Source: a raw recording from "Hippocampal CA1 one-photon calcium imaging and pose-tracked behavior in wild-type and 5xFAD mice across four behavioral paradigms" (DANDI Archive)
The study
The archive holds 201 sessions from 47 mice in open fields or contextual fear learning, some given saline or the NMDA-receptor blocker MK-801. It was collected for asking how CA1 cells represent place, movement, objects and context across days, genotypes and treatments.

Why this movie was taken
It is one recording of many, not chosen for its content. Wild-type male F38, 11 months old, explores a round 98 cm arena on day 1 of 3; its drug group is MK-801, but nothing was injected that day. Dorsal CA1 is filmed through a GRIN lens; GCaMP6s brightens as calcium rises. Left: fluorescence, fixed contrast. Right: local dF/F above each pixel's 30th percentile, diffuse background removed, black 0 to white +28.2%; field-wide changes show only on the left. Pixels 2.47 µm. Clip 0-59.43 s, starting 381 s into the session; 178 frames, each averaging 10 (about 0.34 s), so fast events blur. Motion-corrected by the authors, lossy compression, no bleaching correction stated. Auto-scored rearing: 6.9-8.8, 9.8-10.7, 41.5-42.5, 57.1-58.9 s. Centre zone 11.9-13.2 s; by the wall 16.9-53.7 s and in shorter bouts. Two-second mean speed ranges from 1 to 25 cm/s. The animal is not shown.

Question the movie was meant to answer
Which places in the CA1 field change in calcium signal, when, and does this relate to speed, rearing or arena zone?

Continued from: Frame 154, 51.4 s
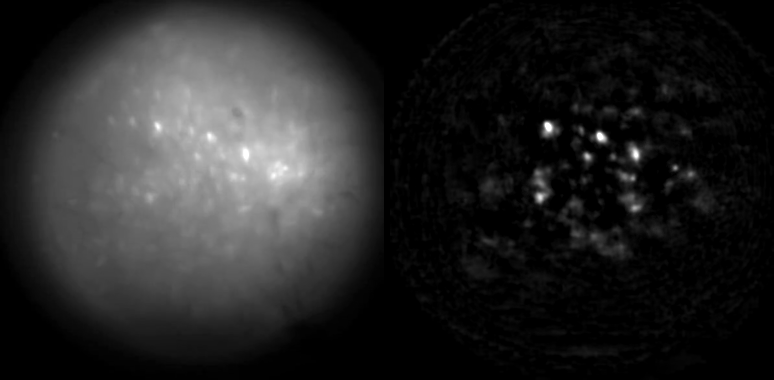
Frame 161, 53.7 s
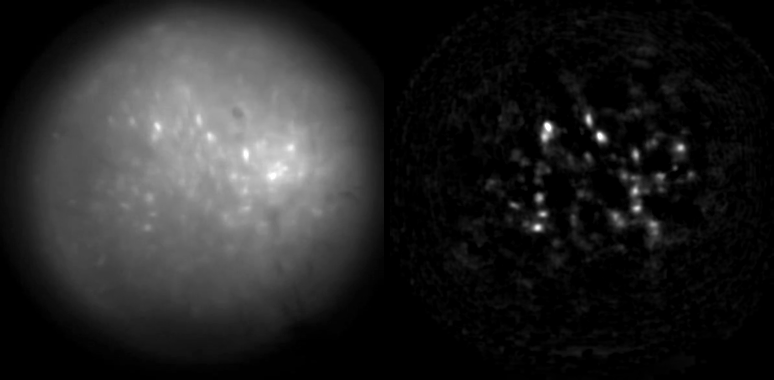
CA1 recruits several new cells in sequence as the long wall bout nears its end (53.7 s) and the mouse slows from 23 to 15 cm/s. A cell beside the second strong upper cell is weak at 52.4 s but bright by 53.1 s, in raw fluorescence too, as a burst of firing would predict. Another, at the edge of the brightest raw cluster, appears by 53.1 s and strengthens to about 53.4 s. Below the lateral cell, one source rises at 52.0 s and later eases, and a second, lower one jumps at 53.7 s. This order suggests separate firing, perhaps in successive place fields.

The two strong upper cells are still bright but keep declining, so their firing has probably slowed. The cell reactivated around 51 s fades as its calcium clears, so that response was brief. A column below it fills in by 53.1 s, but low raw points also sharpen as diffuse patches fade, so refocusing may contribute there. Raw fluorescence across the field is at its highest of the clip around 52.4 s, just after the fastest running of this bout.

Most onsets precede the end of the wall bout and none accompanies a scored rear; approach, heading or speed remain possible.

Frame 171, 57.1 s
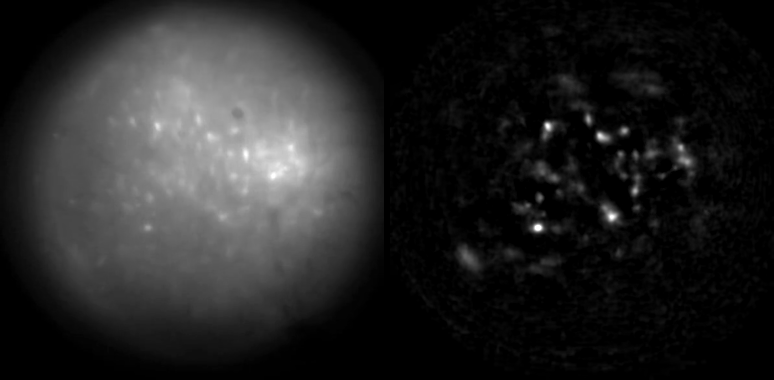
CA1 recruits another cell below the column and keeps the low cell that jumped at 53.7 s bright, now that the mouse has left the wall for the middle zone (54.0 s) at a steady 14-15 cm/s. The low cell peaks by 54.7 s and has lost only about a fifth of its raw rise by 57.1 s, slow enough that some further firing is possible, though no second rise is seen. The new cell is not distinct from a faint streak at 54.7 s, but is clear by 55.4 s, strongest around 55.7-56.1 s and already about a quarter lower by 57.1 s, so the two cells decay at different rates side by side. It also brightens in raw fluorescence, as a burst would predict; the haze beside it may be neuropil or scattered light.

A cell beside the second strong upper cell also appears by 55.4 s, and signal at the edge of the bright cluster spreads downward, perhaps to a neighbour. The first upper cell and the column weaken as calcium clears. A blurred far lateral patch, growing from 54.4 s, is probably out of focus, as are those near the top.

The main onsets precede the rear starting at 57.1 s, so the rear did not trigger them; the mouse had just changed zone without changing speed, so position is likelier than speed.

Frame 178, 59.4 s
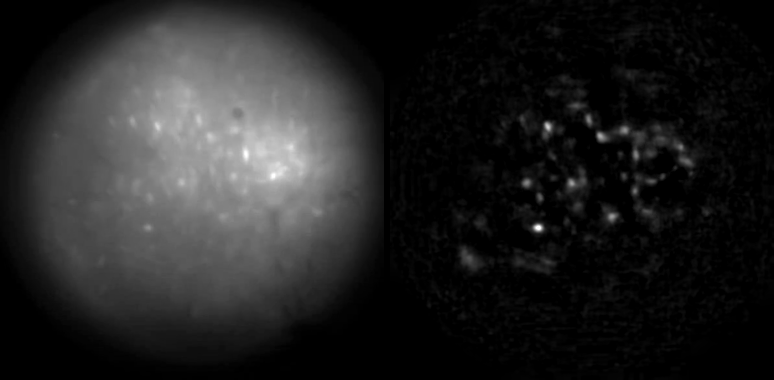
CA1 passes through the scored rear (57.1-58.9 s) mostly losing signal, with two new cells emerging as it ends. The cell below the column fades to half its peak in about three seconds, as expected when firing stops or slows and calcium is cleared. The upper cells and the far lateral patch also weaken. The low cell recruited at 53.7 s still looks strong, but clipping hides a smooth fall; its raw rise ends about 40% below its peak with no new increase, so slow clearance explains it without firing during the rear. The mouse averages 14 cm/s early in this bout and 8 cm/s at its end, so it includes movement.

Between the upper and low cells, one source becomes clear by 59.1 s and strengthens by 59.4 s, when it is also plain in raw fluorescence. A second, faint from 58.4 s, brightens at 59.4 s. Both fit new firing, but the clip ends before their decay can be seen.

A hazy arc grows around the bright cluster from 58.4 s, more like neuropil or a posture-related focus shift than new somata.

Across the four rears, no source rises in more than two, which is no more than chance would give, and turnover within the long wall bout also argues against zone alone. What does follow behaviour is the raw signal of the whole field, which rises after fast stretches and falls when the mouse is slow.

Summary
Dorsal CA1 pyramidal cells probably make most of the compact signals: spike bursts admit calcium, GCaMP6s brightens, and the signal then clears, losing half in about 3 to 4.5 s for several brief responses. A sparse, changing set was active throughout. New cells switched on from 3 to 6 s as running began, cell signals were weakest near 8.4 s, and others followed around the centre visit (11-13 s). Neighbours beside the brightest cluster came on in turn at 18-20 s, and separated cells rose nearly together at 19.1-20.1 s and 27.5-28.2 s. Several cells fired more than once: an isolated far lateral cell at the start and 25.5 s, a lateral cell at 28 and 44 s, an upper cell at 30, 36.6 and again by 43.6 s, and a cell near the bright cluster at 39 and 50-51 s. Two bright-cluster cells rose by 34 s, a second upper cell at 45 s and a low cell at 53.7 s; most signals declined during the final rear. Beneath these, raw fluorescence of the whole field swung by about 18%, lowest when the mouse was slow (3, 30, 35 and 46 s) and highest near 52 s.

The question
Partly. Compact changes are scattered through the central field, including the tight group at 19.5 s, the bright-cluster pair at 34.2 s, the upper cells at 45.7 s and the low cell at 59.4 s. Speed relates to the diffuse signal: the field mean in 2 s bins follows speed (r about 0.5 with no lag, 0.7 one bin later), better than any of 25 shifted versions of the speed record, and three other recordings show the same sign. The compact cells do not share this: their fit to speed is no better than chance, and strong cells switched on at 1-2 cm/s (28 and 45 s). No source rose in more than two of the four scored rears, as chance predicts, and two of those bouts overlap running. Turnover within one long wall bout excludes zone as the sole cause, and one centre visit cannot establish centre coding. Place coding is untested without position.

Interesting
1. The diffuse signal rises with running while individual cells do not. Neuropil and out-of-focus cells may follow locomotor state, but one-photon background also carries blood-flow and focus changes [PMC5871355], and running changes apparent brightness even of calcium-insensitive GFP, by about 1% in cortex [PMC12119086]. The link is fairly certain, its cause is not; a calcium-independent reference channel would test it.

2. Response lengths differ greatly. The upper cell fired in at least three bursts by 44 s, then declined smoothly over some ten seconds, whereas others halved in three to four and a half. Repeated firing to 44 s is fairly certain; later firing is not, because display clipping hides the decline. Spike inference aligned to position over the whole session would show whether bursts recur at one place.

3. Neighbours were recruited in sequence at 18-20 s, suggesting shared input or chance overlap of fields. Confidence is low: scattered light inflates clustering, and a two-photon study of freely moving mice found no local clustering of CA1 place cells [PMC12933062]. Demixing the sources and comparing correlation with distance against shuffled data would test it.

4. Separated cells rose together at 19.1-20.1 s at moderate speed and at 27.5-28.2 s near rest, when ripples are possible. Confidence is low because averaging hides spike order. Full-rate traces would show whether the groups recur; simultaneous LFP would test for ripples.

